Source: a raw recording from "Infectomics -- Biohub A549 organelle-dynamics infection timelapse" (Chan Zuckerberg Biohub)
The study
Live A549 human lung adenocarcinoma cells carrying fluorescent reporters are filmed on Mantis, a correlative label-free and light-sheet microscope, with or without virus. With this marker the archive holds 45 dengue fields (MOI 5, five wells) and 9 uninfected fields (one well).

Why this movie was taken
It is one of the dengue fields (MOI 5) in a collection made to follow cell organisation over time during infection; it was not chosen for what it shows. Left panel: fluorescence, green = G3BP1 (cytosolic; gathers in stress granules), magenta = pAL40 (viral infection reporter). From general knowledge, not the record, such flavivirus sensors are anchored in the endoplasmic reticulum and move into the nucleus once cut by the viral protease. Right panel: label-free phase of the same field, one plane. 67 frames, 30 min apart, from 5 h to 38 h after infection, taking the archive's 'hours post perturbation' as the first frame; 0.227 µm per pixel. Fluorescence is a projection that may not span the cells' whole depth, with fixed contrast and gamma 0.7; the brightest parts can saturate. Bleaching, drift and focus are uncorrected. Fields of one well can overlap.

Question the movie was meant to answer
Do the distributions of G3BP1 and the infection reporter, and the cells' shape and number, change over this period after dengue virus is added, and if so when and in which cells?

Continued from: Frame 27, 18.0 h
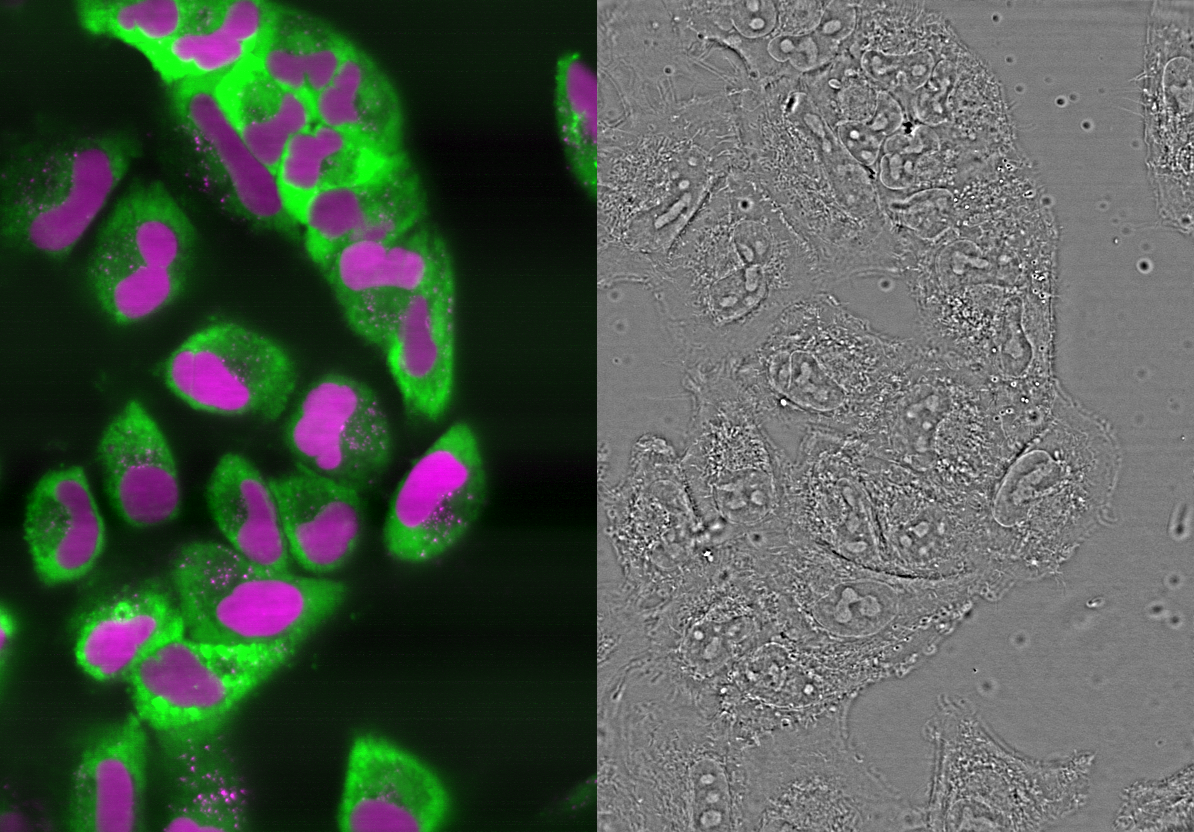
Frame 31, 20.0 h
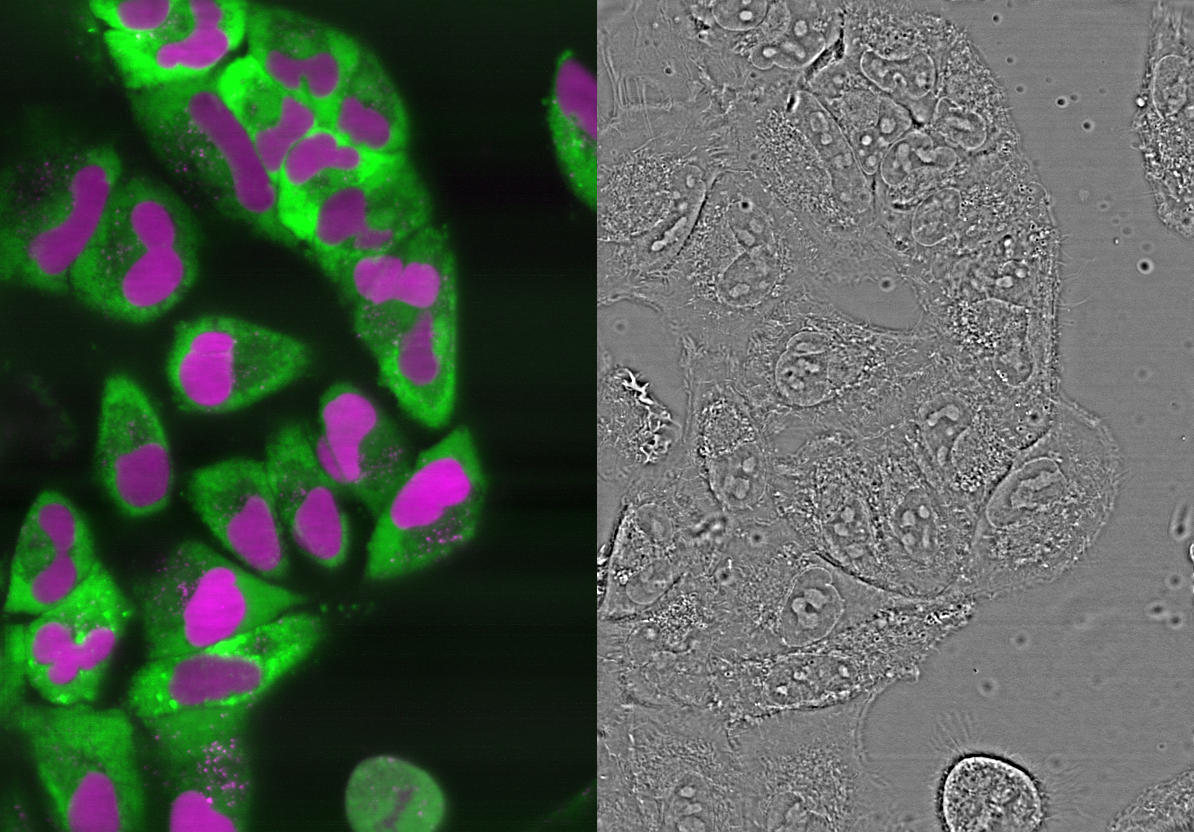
Stress granules now appear to be resolving in several cells, which suggests translation is recovering at least partly. In the lower-left pair, the left neighbour re-spreads by 18.5 h but keeps a bright G3BP1 mass, so contraction alone did not cause it and a second onset of condensation looks more likely. The ring gives way to that compact mass by 19.0 h, which breaks into smaller pieces at 19.5 h; by 20.0 h mostly diffuse G3BP1 and small puncta remain. Its nucleus becomes strongly lobed but still retains pAL40. In the first cell, coarse condensates dwindle to a few foci as it elongates. The far-edge cell's foci give way to a large bright body by 19.0 to 19.5 h, and its visible part is nearly smooth by 20.0 h. Dephosphorylation of eIF2α or viral suppression could explain this, though G3BP1 does not measure translation directly.

Division also resumes: the reporter-positive cell at the lower edge has an intact nucleus at 19.5 h, but by 20.0 h has rounded up with retraction fibres, mixing reporter and G3BP1 around a dark bar, probably its metaphase plate. Nuclear pAL40 elsewhere changes little.

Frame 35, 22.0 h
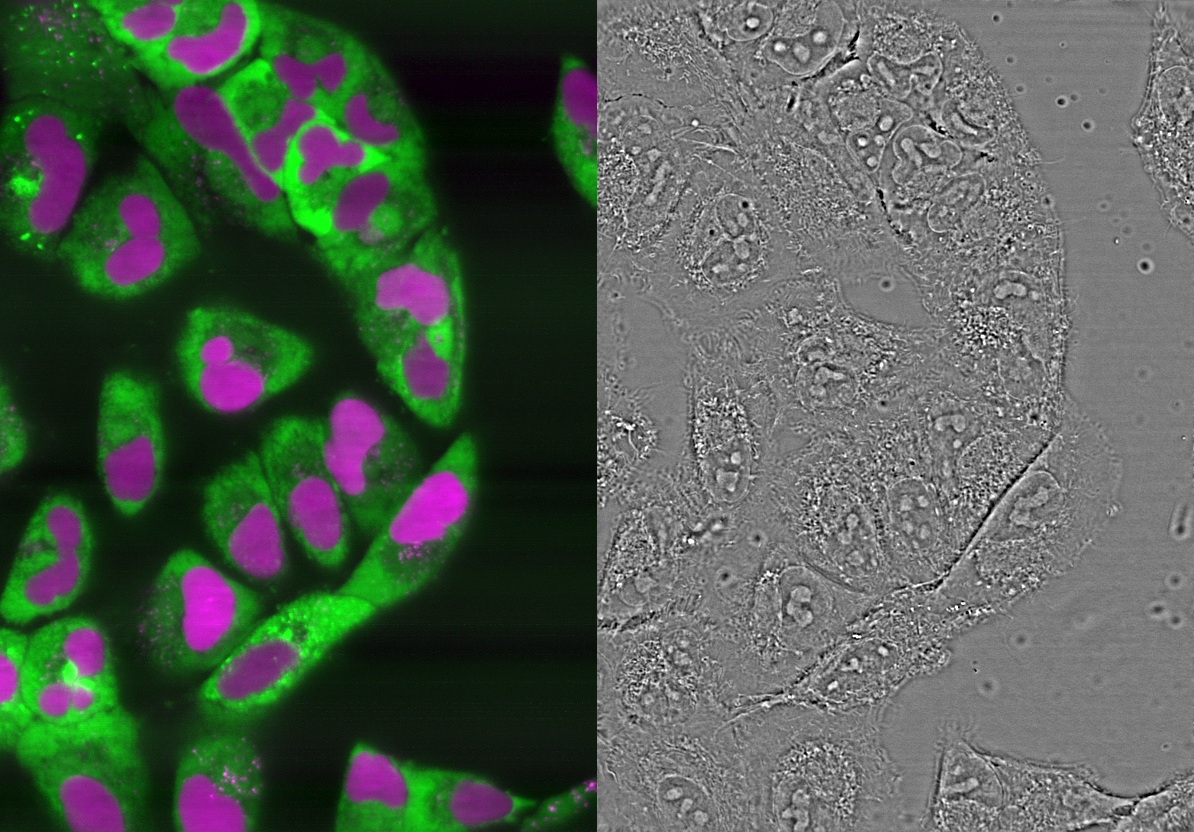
Stress granules start in another infected cell, while recovery in the lower-left pair proves incomplete. In the cell with the long, curved nucleus at the upper-left edge, G3BP1 is diffuse at 20.5 h, forms a perinuclear cluster and small peripheral foci at 21.0 h, and has coarser condensates by 22.0 h. This cell had long carried nuclear pAL40, so onset lags protease activity by many hours, perhaps when viral RNA sensing crosses its threshold.

My reading that the lower-left pair was resolving was premature for the left cell: its G3BP1 gathers again from 20.5 h into one or two rounded bodies in the cleft between its nuclear lobes. Granules may form there repeatedly, and might press on the nucleus, though lobing also occurs without them. The elongated partner loses its coarse foci by 22.0 h but keeps fine puncta.

The rounded lower-edge cell, still in mitosis at 20.5 h, has become two daughters with pAL40-positive nuclei by 21.0 h, and they then spread.

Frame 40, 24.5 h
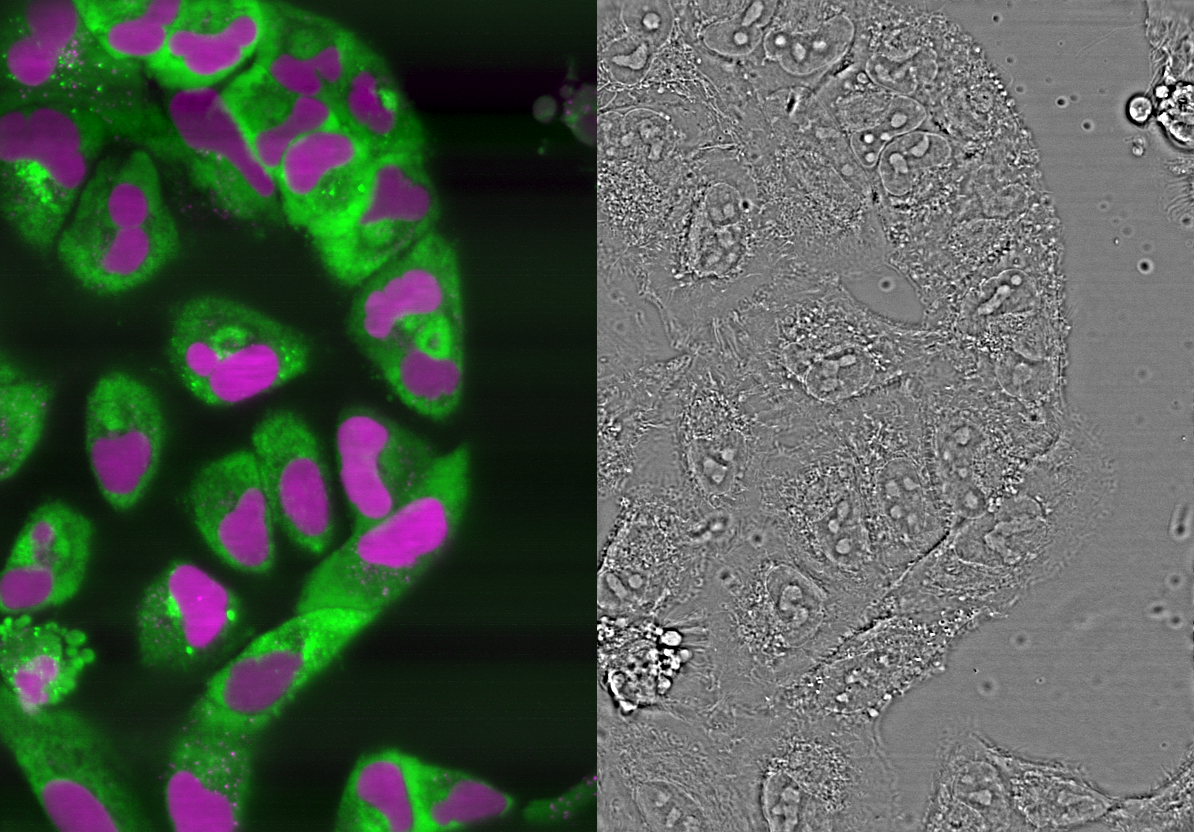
Infected cells have begun to die, while the stress response reaches more of their neighbours. The reporter-positive cell at the far edge collapses into blebs between 22.0 and 22.5 h, and its remnants lose most fluorescence by 24.5 h, consistent with later membrane leakage. The lower-left cell with G3BP1 bodies between its nuclear lobes is still spread at 24.0 h, but by 24.5 h has shrunk and blebbed around compacted nuclear pAL40. Such abrupt collapse suggests apoptosis, though no caspase marker confirms it. Both cells had condensed G3BP1 before dying, but differently: the far-edge cell's granules had dissolved, in its visible part, about 2.5 h before collapse, while the second cell's bodies persisted. Condensation may mark cells under strain without timing their death.

G3BP1 condenses at 23.5 h in the strongly reporter-positive cell beside the elongated one, forming round bodies as its diffuse pool dims, and as scattered foci in the G3BP1-bright upper island. Foci appear in the central cell with the small nuclear lobe at 24.5 h. A G3BP1 ring between two nuclei on the outer margin, already present at 21.5 h, persists, perhaps around a vacuole. The elongated cell's puncta instead fade. No cell clearly enters mitosis.

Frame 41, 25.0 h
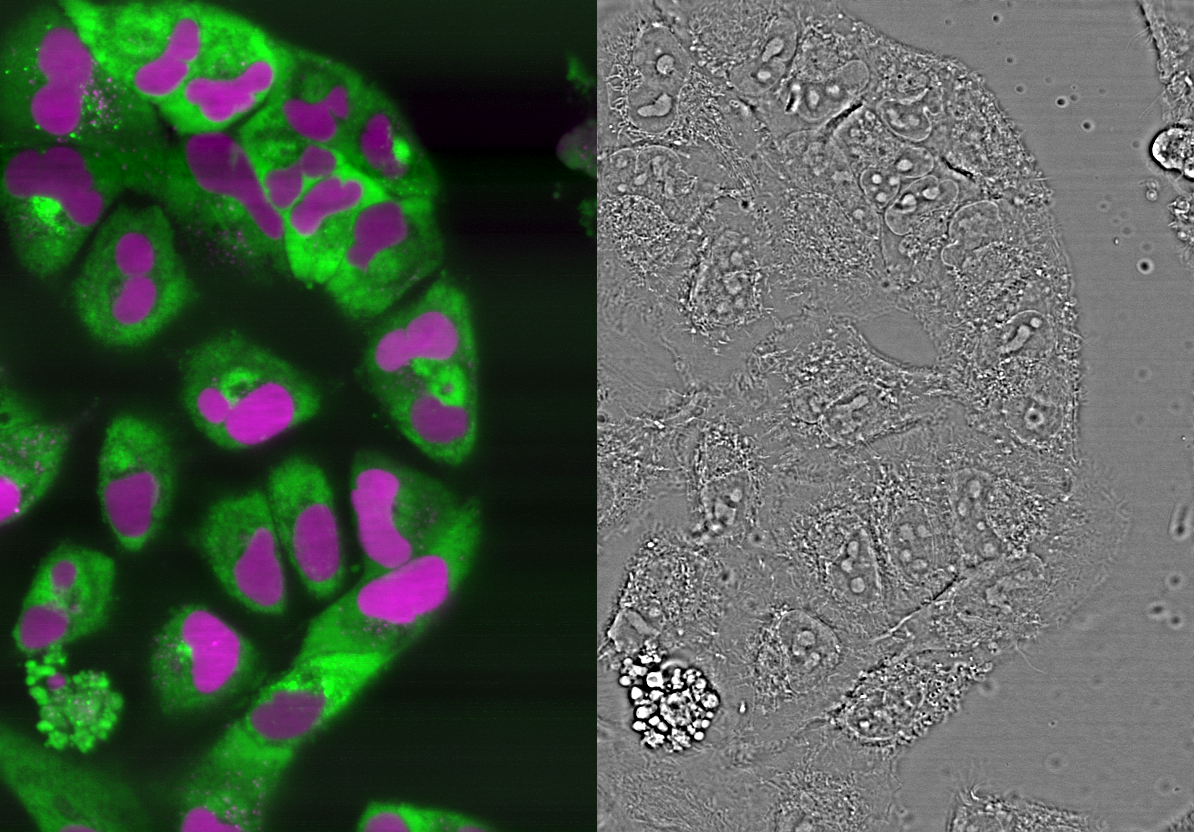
The lower-left cell that collapsed at 24.5 h has moved on to fragmentation. By 25.0 h its compact nuclear pAL40 is gone apart from one small body among the blebs and faint traces in the main cluster, so the nucleus has probably broken up or lost its envelope barrier. G3BP1 still fills many of the vesicles, suggesting that their membranes have not all leaked. This progression within 30 min supports apoptosis, still without a caspase marker. The adjoining cell, with its paired nuclear lobes, remains spread and intact.

G3BP1 condensation elsewhere is quickly reversible. The strongly reporter-positive cell loses its round bodies at the nuclear edge, keeping a smaller cluster in the nuclear concavity. The central cell loses its peripheral foci but keeps a perinuclear ring, so the onset I noted there was brief, unless the foci left the imaged depth. Nuclear pAL40 stays strong in both, so condensates may dissolve without loss of the infection signal. No cell clearly enters mitosis.

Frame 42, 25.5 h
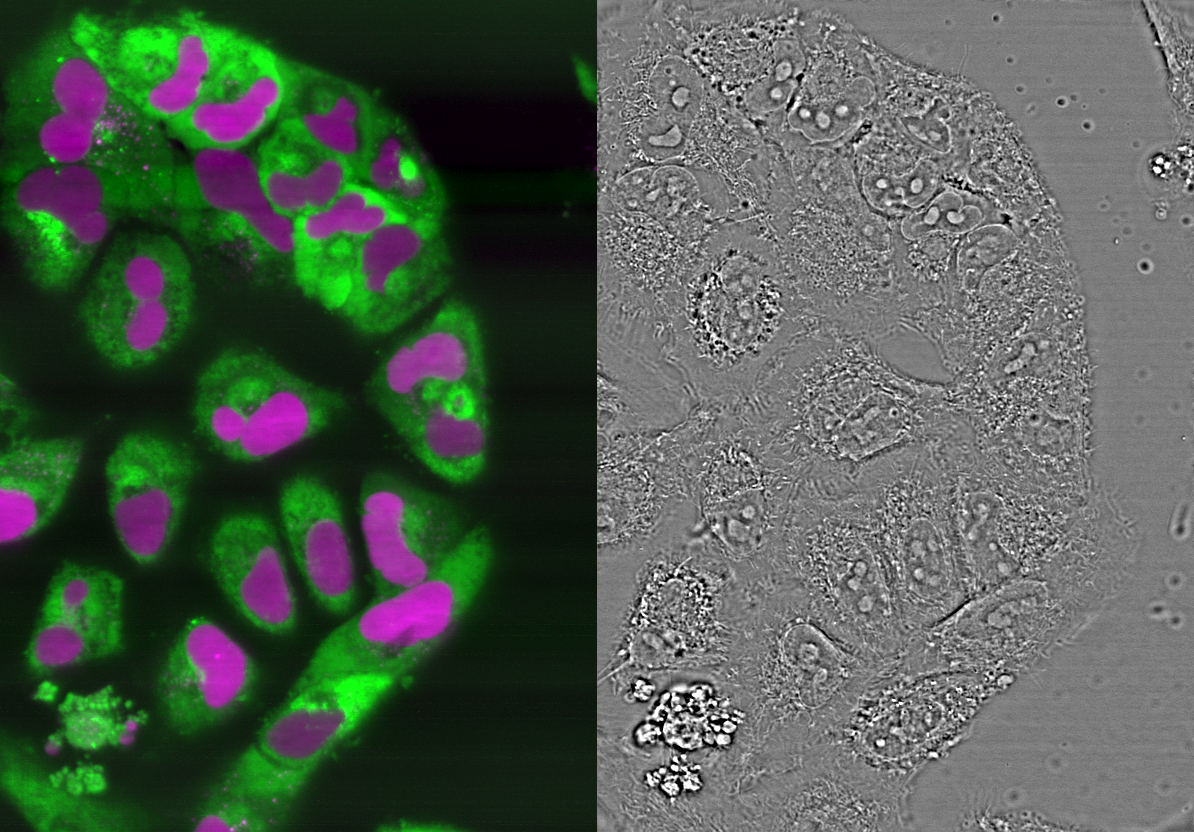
The dead lower-left cell is now breaking apart into separate pieces. Its blebs, one connected mass at 25.0 h, lie by 25.5 h in a central remnant and two detached clusters, and several small pAL40 bodies sit at the remnant's edges. Nuclear fragmentation into apoptotic bodies therefore explains the loss of the compact nucleus better than wholesale leakage, so my 25.0 h reading missed pieces that were probably hidden or outside the imaged depth. G3BP1 remains in many vesicles, suggesting membranes that still hold protein. The adjoining cell stays spread with intact nuclei, so death has not spread to it.

Condensates continue to remodel in living cells. The strongly reporter-positive cell loses most of its focus in the nuclear concavity but gains small foci at the top of its nucleus. The central cell's perinuclear ring becomes more diffuse, consistent with continued dissolution. On the outer margin, the G3BP1 ring between two nuclei persists. Nuclear pAL40 holds steady, and no cell clearly enters mitosis.

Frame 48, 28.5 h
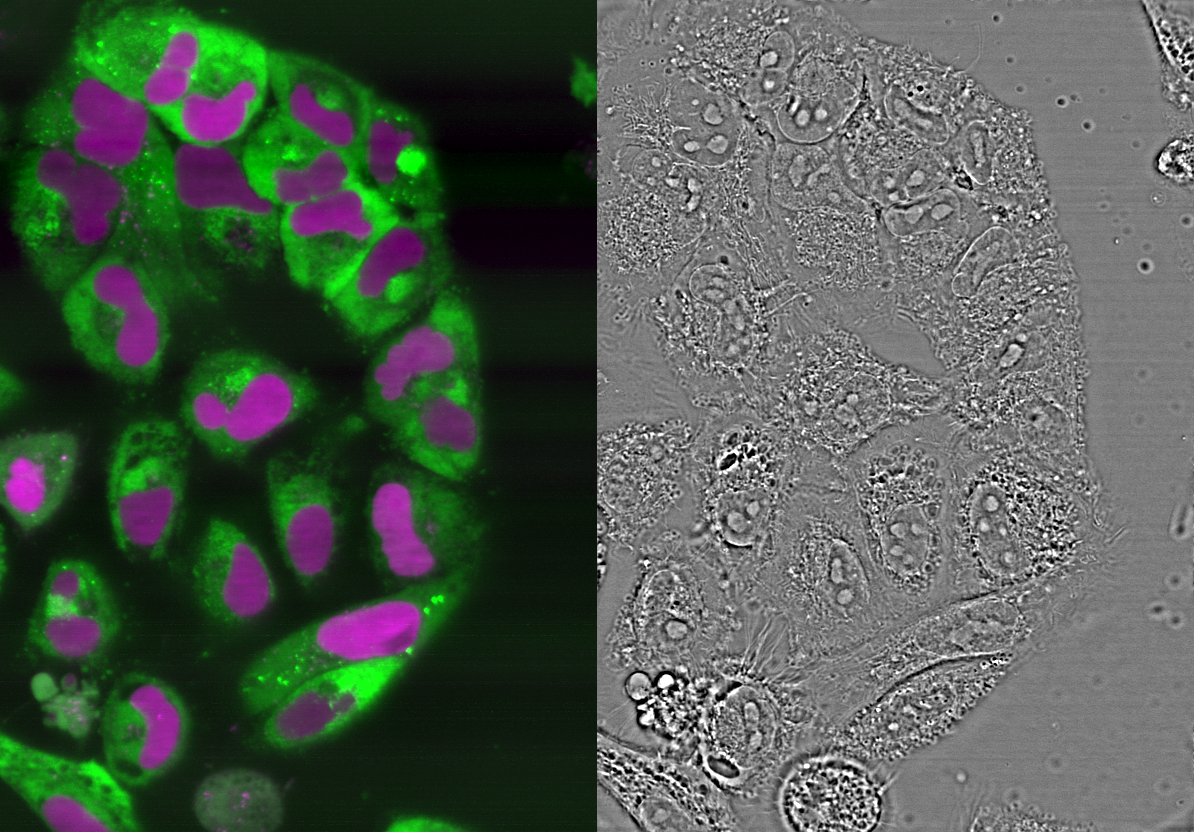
Stress signalling in infected cells is starting and stopping repeatedly rather than rising steadily. The central cell with the small nuclear lobe forms scattered G3BP1 foci at 26.0 h, which cluster near its nucleus and fade by 28.5 h, so the dissolution I described at 25.5 h was only a pause. The strongly reporter-positive elongated cell is smooth at 27.0 h but carries many small granules by 27.5 h. A bright G3BP1 body enlarges in a cell at the upper outer edge, while the ring between two nuclei disappears by about 27.0 h.

Several living cells also form vacuoles that exclude G3BP1 and look low-density in phase. In two upper cells they swell and largely clear by 28.0 h; in a cell left of centre they develop from 27.5 h. Swollen endosomes or macropinosomes are likely.

Division resumes despite this. A cell at the left edge is round at 27.5 to 28.0 h, mixing pAL40 with G3BP1 and holding retraction fibres, and by 28.5 h a spread cell with a re-formed, strongly pAL40-positive nucleus takes its place, presumably a daughter. At the lower edge another cell rounds up at 28.0 h on long retraction fibres, its reporter dispersed; mitosis is the likeliest reading, as its outline is smooth. Nuclear pAL40 otherwise persists.

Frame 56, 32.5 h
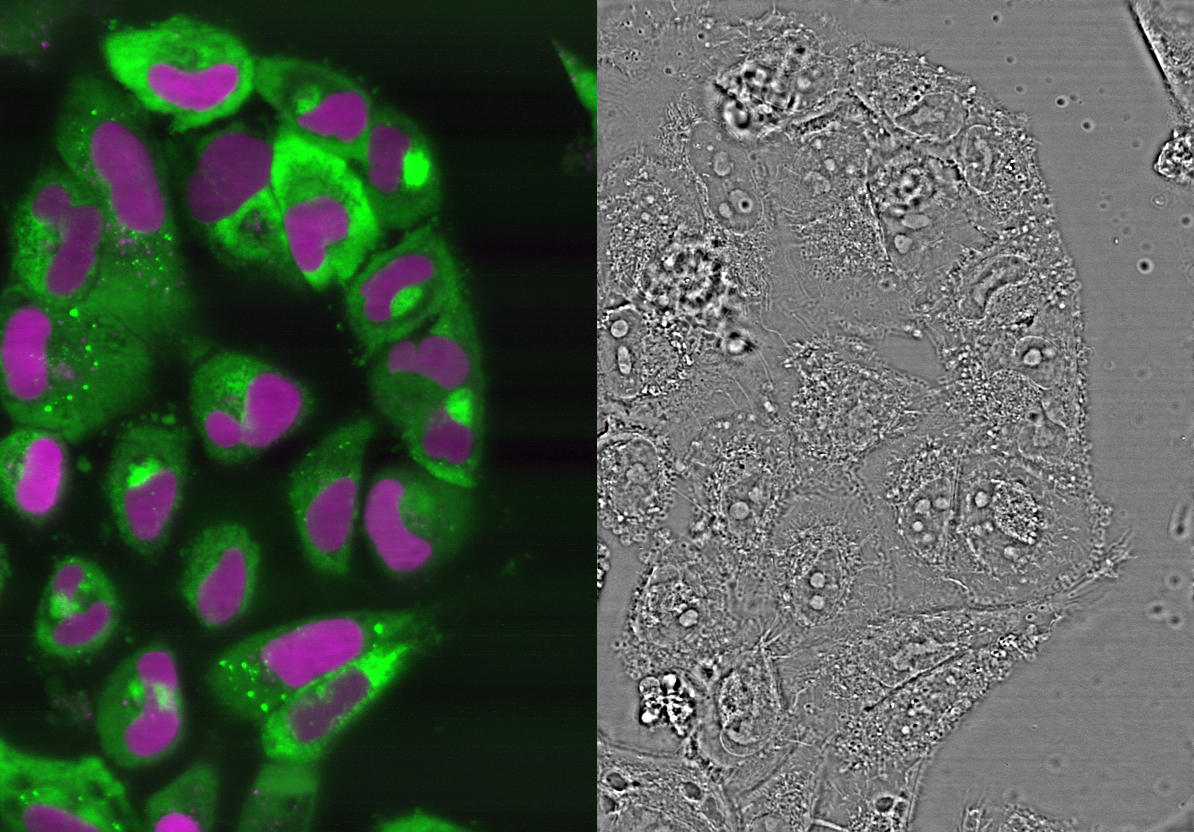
Infected cells are now being lost within the island, while others still divide. Between 28.5 and 29.0 h the upper cell with the dimmer lobed nucleus vanishes from fluorescence, leaving blebbed, out-of-focus material in phase, so it probably died and lifted above the imaged depth. The top cell with paired nuclear lobes, which carried G3BP1 granules from about 30 h, follows, blebbing by 32.0 h, while its crescent-nucleus neighbour survives. Left of centre, a cell that had formed G3BP1 granules by 30.5 h is still spread at 31.0 h, but by 31.5 h has collapsed into blebs around broken pieces of nuclear pAL40, as in apoptosis. A flat, granule-bearing cell then moves into its place by 32.0 h. Older apoptotic remnants lose their G3BP1, consistent with late membrane leakage.

The rounded cell at the lower edge becomes two by 29.0 h, with pAL40 back in both nuclei, and both then spread.

Vacuoles left of centre clear by about 30 h. Granules grow coarser in the elongated cell, and nuclear pAL40 persists in survivors, so continued infection does not dictate one fate.

